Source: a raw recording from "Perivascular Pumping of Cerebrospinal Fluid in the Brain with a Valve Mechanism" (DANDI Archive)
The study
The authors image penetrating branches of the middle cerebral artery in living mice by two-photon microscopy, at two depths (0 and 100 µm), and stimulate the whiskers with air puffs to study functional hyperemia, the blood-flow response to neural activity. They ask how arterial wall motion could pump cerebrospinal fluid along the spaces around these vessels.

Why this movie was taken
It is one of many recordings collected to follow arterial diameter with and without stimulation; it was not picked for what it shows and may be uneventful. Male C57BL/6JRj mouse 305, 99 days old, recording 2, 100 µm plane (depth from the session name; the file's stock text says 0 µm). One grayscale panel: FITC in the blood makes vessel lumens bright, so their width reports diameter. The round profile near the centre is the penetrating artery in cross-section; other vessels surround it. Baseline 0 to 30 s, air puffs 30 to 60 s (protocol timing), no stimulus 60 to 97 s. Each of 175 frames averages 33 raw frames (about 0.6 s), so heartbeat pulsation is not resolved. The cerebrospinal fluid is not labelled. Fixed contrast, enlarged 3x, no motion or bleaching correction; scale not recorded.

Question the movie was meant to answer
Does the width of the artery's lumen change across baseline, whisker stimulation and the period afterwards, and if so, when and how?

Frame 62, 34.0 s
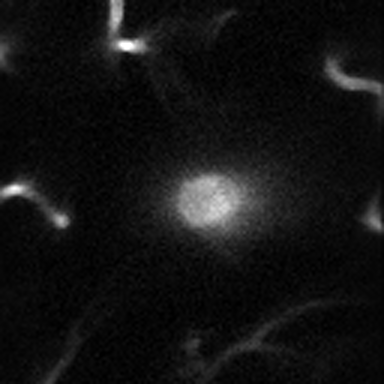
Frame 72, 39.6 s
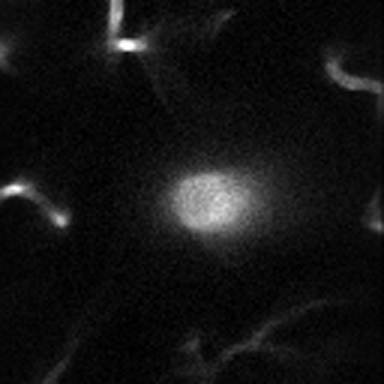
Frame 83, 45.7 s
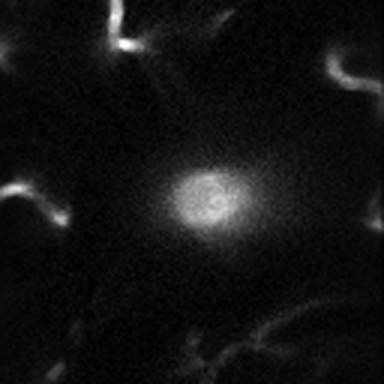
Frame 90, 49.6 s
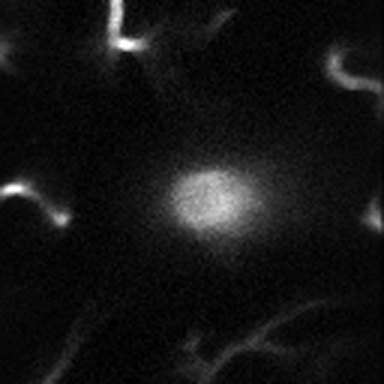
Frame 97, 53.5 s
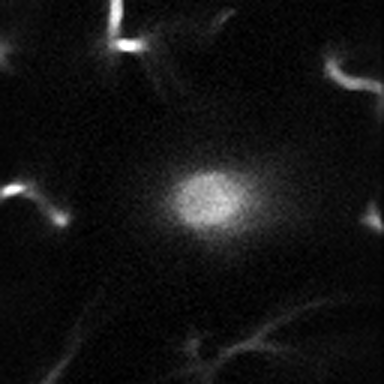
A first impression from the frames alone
Repeated stalls leave the dark gap in nearly the same stretch of vessel. Seen in frames: the contact sheets at 30.1, 45.7, 46.8, 55.2, 58.0, 83.1 and 88.6 s all show two bright pieces with a gap in about the same stretch, shifted only slightly between episodes. The notes stressed that each pattern was different; compared side by side, the similarity is as striking. Inference: this may be a preferred arrest site, such as a local narrowing, a pericyte, a bend or a cell that repeatedly sticks, rather than a random arrangement of blood cells each time. Alternatively the vessel dips out of the plane there and the gap is seen only when contrast is high.

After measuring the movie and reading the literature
The noticed gap drifts; another dark spot stays
A small brain blood vessel in one living mouse stopped flowing six times in 97 seconds; the dark gap first noticed was in a different place in most stops and missing in one, while a short spot just above a vessel fork was dark in all six, for a reason this movie cannot show.

Three tests that would settle this could not be run: a kymograph at the raw rate, a depth stack, and pericyte or leukocyte labels. What follows is one fork in one mouse.

The thin vessel at the lower left is a trunk that divides into two fainter branches. FITC marks plasma, so cells are dark (established). Each frame averages 33 raw frames, so moving cells blur into grey and a sharp gap shows only when blood stands still; averaging hides fast passages and the order of events at onset, but cannot make a gap stay for many frames. The kymograph shows six stalls. Duplicate frames and drift do not explain them, and neighbouring vessels change by at most about 1.2 SD at the onset of the long ones.

The reader's gap is real but 'nearly the same stretch' holds only loosely. It is present in 5 of 6 stalls, with centres at about 34, 36, 26, 41 and 18 px, and absent in frames 1-4. No trunk position is dark in more than 4 of 6. The scatter cannot be told from uniform placement, p 0.08-0.40, but so few positions could not exclude clustering either. Two stalls match (r 0.90), others are anticorrelated. The gap creeps toward the lower left in four stalls and the other way in one two-frame stall. The same pixels fill during flow, so it is not a dip out of plane. I infer arrested cells, not a fixed obstruction.

A different spot is more consistent. Just above the fork in the left branch, a stretch is dark in 6 of 6 stalls, and in 52 of 55 stall frames against 6 of 112 flowing frames. The part dark in all six is only 5-6 px, and 112-113 is weak (1 of 2 frames). A shift test gives p 0.0006-0.038, or 0.096 on one statistic without 112-113. The spot is dim even in flow, but the equally dim right branch has no window dark in more than 2 of 6. It was chosen after looking. Recording 4 opens stalled with the same place dark, possibly the same stall, so no independent repeat is established. A catching cell, a narrowing, an obstruction beyond the frame and coincidence all remain; cause is untested.

Repeated stalls of the same capillaries are known (PMC10495839; PMC12340613), as are preferred block sites near pericyte somata (PMC11537984). Only this one followed fork is left as new. Stalled patterns also occur in other capillaries in 3 of 5 movies opened. The source paper could not be read.

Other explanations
1. Fixed obstruction at the trunk gap (reader's reading): about 10%. For: two stalls coincide. Against: absent in 1 of 6 stalls, displaced, creeping.
2. Trunk dips out of the plane at the gap: under 3%. Against: same pixels bright in flow and in other stalls.
3. Dip out of plane or weak signal at the second spot: about 20%. For: dim in flow, and the sharp drop at S 71-74 lies where brightness falls anyway, so the constant lower edge is not independent evidence. Against: 0.2-0.45 of its own flow level, while equally dim right-branch windows stay mostly 0.4-1.6.
4. Chance cell positions at the second spot: about 15%. For: only six episodes, post hoc. Against: checks.
5. Obstruction out of view beyond the frame edge: not excluded; it would explain the whole fork stopping and is compatible with the second spot only as coincidence.
6. Focus shift or motion: under 5%. At the onset of the three long stalls, changes in the artery and four neighbouring regions are mostly within one SD; the largest are a fall in the right vessel from 0.148 to 0.128 (about 1.2 SD) and artery falls of about 0.8 SD.

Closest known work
PMC11537984 (opened), nearest: 119 capillary block sites lie closer to pericyte somata than random placement predicts (p = 3.1e-12). Same: preferred block sites seen as shadows in dyed plasma. Differs: pericytes labelled, many vessels, AD-model work; the passages read do not follow repeated stalls at one spot. What is left as new here is only one fork followed through six stalls.
PMC10495839 (opened): a subset of capillaries stalls repeatedly, mostly under 8 s. Differs: in the passages read, scored per capillary and not by position of the arrested cell.
PMC12340613 (opened): stalls recur in the same capillaries and can last minutes. Differs: measures oxygen.
PMC8962364 (not opened; search listing): pericyte loss leads to stalling through leukocyte-endothelial interaction.

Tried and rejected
Lag-maximised correlation between stalls gave r above 0.9 for most pairs at shifts up to 20 px, because bright-dark-bright is generic; only zero-lag values were used. In the earlier version the second spot was put at S 72-88; the all-six overlap is only 5-6 px, and the fixed lower edge is no longer used as evidence. The earlier 52 of 56 against 9 of 119 came from an automatic stall classifier; with episodes set by hand and brief stalls left out it is 52 of 55 against 6 of 112. One continuous stall from recording 2 to 4: untestable, interval unknown and recording 3 at another depth. Link to whisker puffs: stalls fall before, during and after, too few to test. Cell type: cannot be told. The edge finder is unreliable for frame 4 and for 98-109 gap length (10 px at its threshold, about 18 px on the kymograph). Not run because the data do not allow it: raw-rate kymograph, depth stack, pericyte or leukocyte label.

